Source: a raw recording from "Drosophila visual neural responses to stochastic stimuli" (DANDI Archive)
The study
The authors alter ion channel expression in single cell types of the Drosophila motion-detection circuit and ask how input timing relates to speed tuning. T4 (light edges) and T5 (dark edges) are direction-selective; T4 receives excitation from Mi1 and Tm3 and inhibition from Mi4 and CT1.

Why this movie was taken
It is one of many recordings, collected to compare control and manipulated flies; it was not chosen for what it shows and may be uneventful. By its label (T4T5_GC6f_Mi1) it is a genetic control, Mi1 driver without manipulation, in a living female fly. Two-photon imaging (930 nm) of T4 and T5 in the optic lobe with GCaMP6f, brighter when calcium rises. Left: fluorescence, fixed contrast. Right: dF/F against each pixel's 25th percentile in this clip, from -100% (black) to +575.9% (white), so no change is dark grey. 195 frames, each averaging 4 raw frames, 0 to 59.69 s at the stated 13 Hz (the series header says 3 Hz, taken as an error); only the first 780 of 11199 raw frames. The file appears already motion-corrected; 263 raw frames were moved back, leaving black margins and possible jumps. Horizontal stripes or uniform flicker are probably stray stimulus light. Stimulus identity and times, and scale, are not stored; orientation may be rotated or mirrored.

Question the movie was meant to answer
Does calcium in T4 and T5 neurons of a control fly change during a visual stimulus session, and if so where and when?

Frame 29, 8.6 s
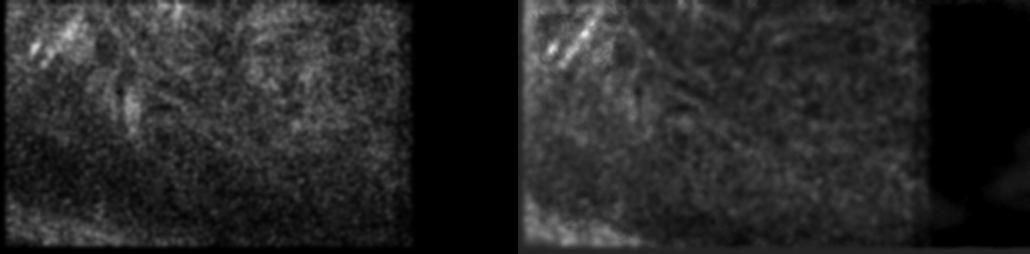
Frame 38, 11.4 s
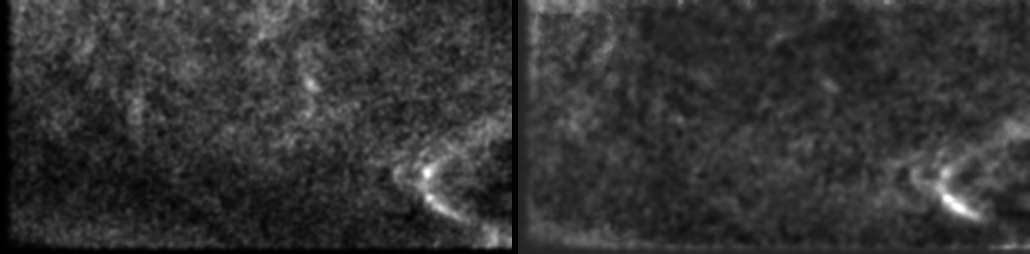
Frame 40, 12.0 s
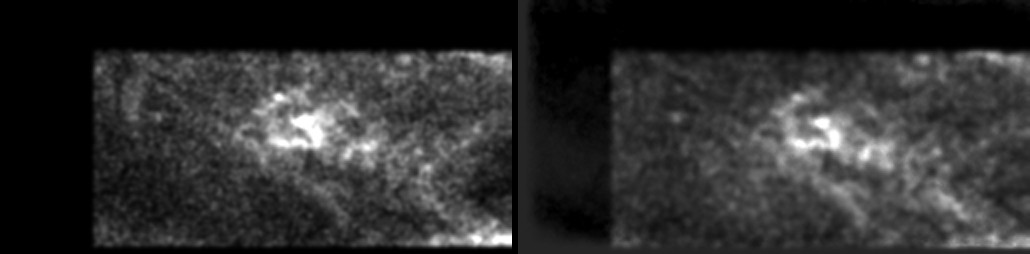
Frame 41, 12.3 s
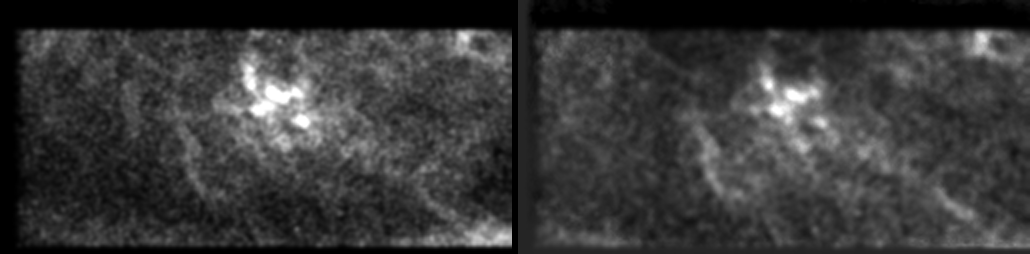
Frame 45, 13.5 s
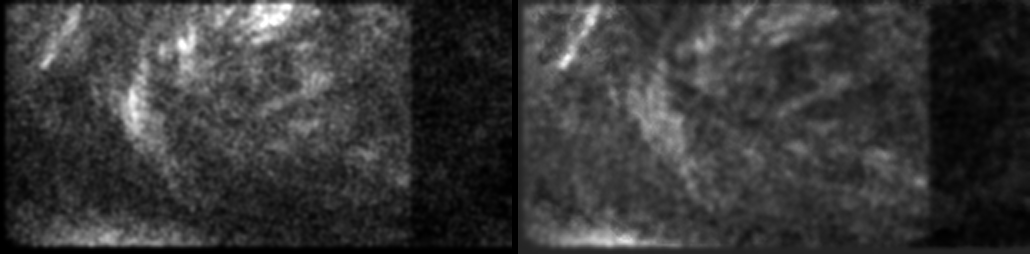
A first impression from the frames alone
Large correction jumps cluster in the response and bright-display periods and recur at the same cycle phase. Seen: in the sheets, wide empty strips occur at 8.6 s, from 11.7 to 23.7 s, from 32.6 to 44.3 s and at 59.7 s, and are absent from the sheet frames at 0 to 7.7, 25.5 to 32.3 and 44.6 to 57.8 s. The averages at 11.7 and 59.7 s, 48 s apart, both mix differently displaced frames. These periods roughly match the rising and bright phases inferred from other flies, while neurites mostly stay in register. Inference: stray light or the moving bright arbors may mislead the registration, or the fly may move more when the display is bright. Either way, the correction is tied to the stimulus and could put stimulus-locked errors into fixed regions of interest.

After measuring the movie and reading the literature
Image alignment slips mostly during lit display periods
In one fly's one-minute clip, 45 of 195 averaged pictures had been shifted sideways by up to a quarter of their width, 41 of them while the display was lit or changing, although the tissue hardly moved, so this is probably a data-processing error and not biology.

T4 and T5 cells brighten when edges cross the fly's view. In this control recording strong responses come near frames 40 and 112, within a slow display cycle of about 24 s timed from other flies. The first reader noticed that empty strips, left where shifted frames were moved back, cluster in the lit periods and recur at the same phase.

Two tests go against the full claim. Recurrence at the same phase is not established: with about two and a half cycles, the signed sequence gives p = 0.081 at the cycle length and 0.20 over all lags. And the proposed cause is reproduced in only one place: a plain correlation with the template finds the applied shift in 11 of 45 displaced frames, all in 1 of 11 episodes; phase correlation finds none.

What stands is the clustering. Wide strips occur in 41 of 109 lit or changing frames and 4 of 86 dark ones (p about 0.03), though one long episode supplies a third of them and the two bright periods differ strongly (5 of 29 and 21 of 28 frames).

The brain probably did not move by this much. Forty of 45 moved-back frames match the template within 6 px, against 146 of 150 others, neurites stay put while the window edge flips, and widths are either small or about 50-65 px. Register alone cannot exclude real motion later realigned, so this remains an inference. Small residual movements are real.

Stray light alone is unlikely: two flies with large background swings have no large shift. Response brightness is the better candidate, because one other control slips, by up to 15 px, at response rise and peak. But CT1-TNT slips are not response-locked, and three of five other movies have none, so failures unrelated to the stimulus remain possible.

The processing of the movie matters. The black strips were made visible by moving 263 raw frames back; averaging four raw frames created the half-dark strips and the mixed frames 39 and 195; and the clip covers only 780 of 11199 raw frames, so two cycles could cluster by chance. The stored offsets themselves were not seen.

Registration errors in two-photon data are already analysed (PMC6305597). The source paper could not be opened. I score this as an artefact: a caution for anyone reusing this file, with no new biology.

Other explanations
1. Real large movement of the fly while the display is lit, later realigned (about 10%). For: clustering; a margin with content in register can also arise this way, so register alone does not exclude it. Against: 0 or 46-66 px with almost nothing between, sharp neurites across flips, and one episode where plain correlation reproduces the shift.
2. Stray light as the sole cause (about 10%). For: 41 of 45 displaced frames are in non-dark periods. Against: 390ctl and Slo-RNAi have strong background swings and 0 frames of 9 px or more; 199ctl slips at response rise and peak, not on the bright plateau.
3. Registration failures on a low-structure field, unrelated to the stimulus (about 20%). For: only 11 episodes, p about 0.03, phase recurrence not significant, CT1-TNT slips not response-locked, 10 of 11 episodes not reproduced. Against: 4 of 86 dark frames against 41 of 109.
4. Correct data damaged by the movie maker's move-back (under 5%). Undoing correct shifts would put tissue out of register; 40 of 45 are in register.

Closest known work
PMC6305597 (passages opened) is the nearest: two-photon registration to a template by maximising correlation, with shifts limited to 1/4 of image width and height and an analysis of motion-correction errors such as local maxima. Same: intensity-based registration of calcium data can settle on a wrong shift. Different: no stimulus locking in the passages read, and another preparation. The 1/4 limit is close to the 66 px maximum here, possibly by coincidence.
PMC12214772 (passages opened): Drosophila larvae, corrections calculated on the calcium-insensitive red channel only, which avoids this problem.
PMC9142688 (abstract only): image distortions impair registration.
fMRI searches returned related papers, none opened; that activation can bias motion estimates is remembered, not checked.
Left as new: only the fact that this public recording carries such slips, mostly in lit periods.

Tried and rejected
Looser strip detection gave 46 false dark-phase frames in 390ctl; fully empty margins gave 0. Overlap was first tested at lags 71-75 (phi about 0) before the cycle was found to be nearer 78; lag 78 was then picked, and the lag-scanned test removed its significance. High-pass, raw and phase correlations did not explain the shifts. The small-shift slope was uninformative in 199ctl and weak in CT1-TNT and Tm3-Slo. The period from the main movie alone (84 frames, r 0.44) was unreliable.

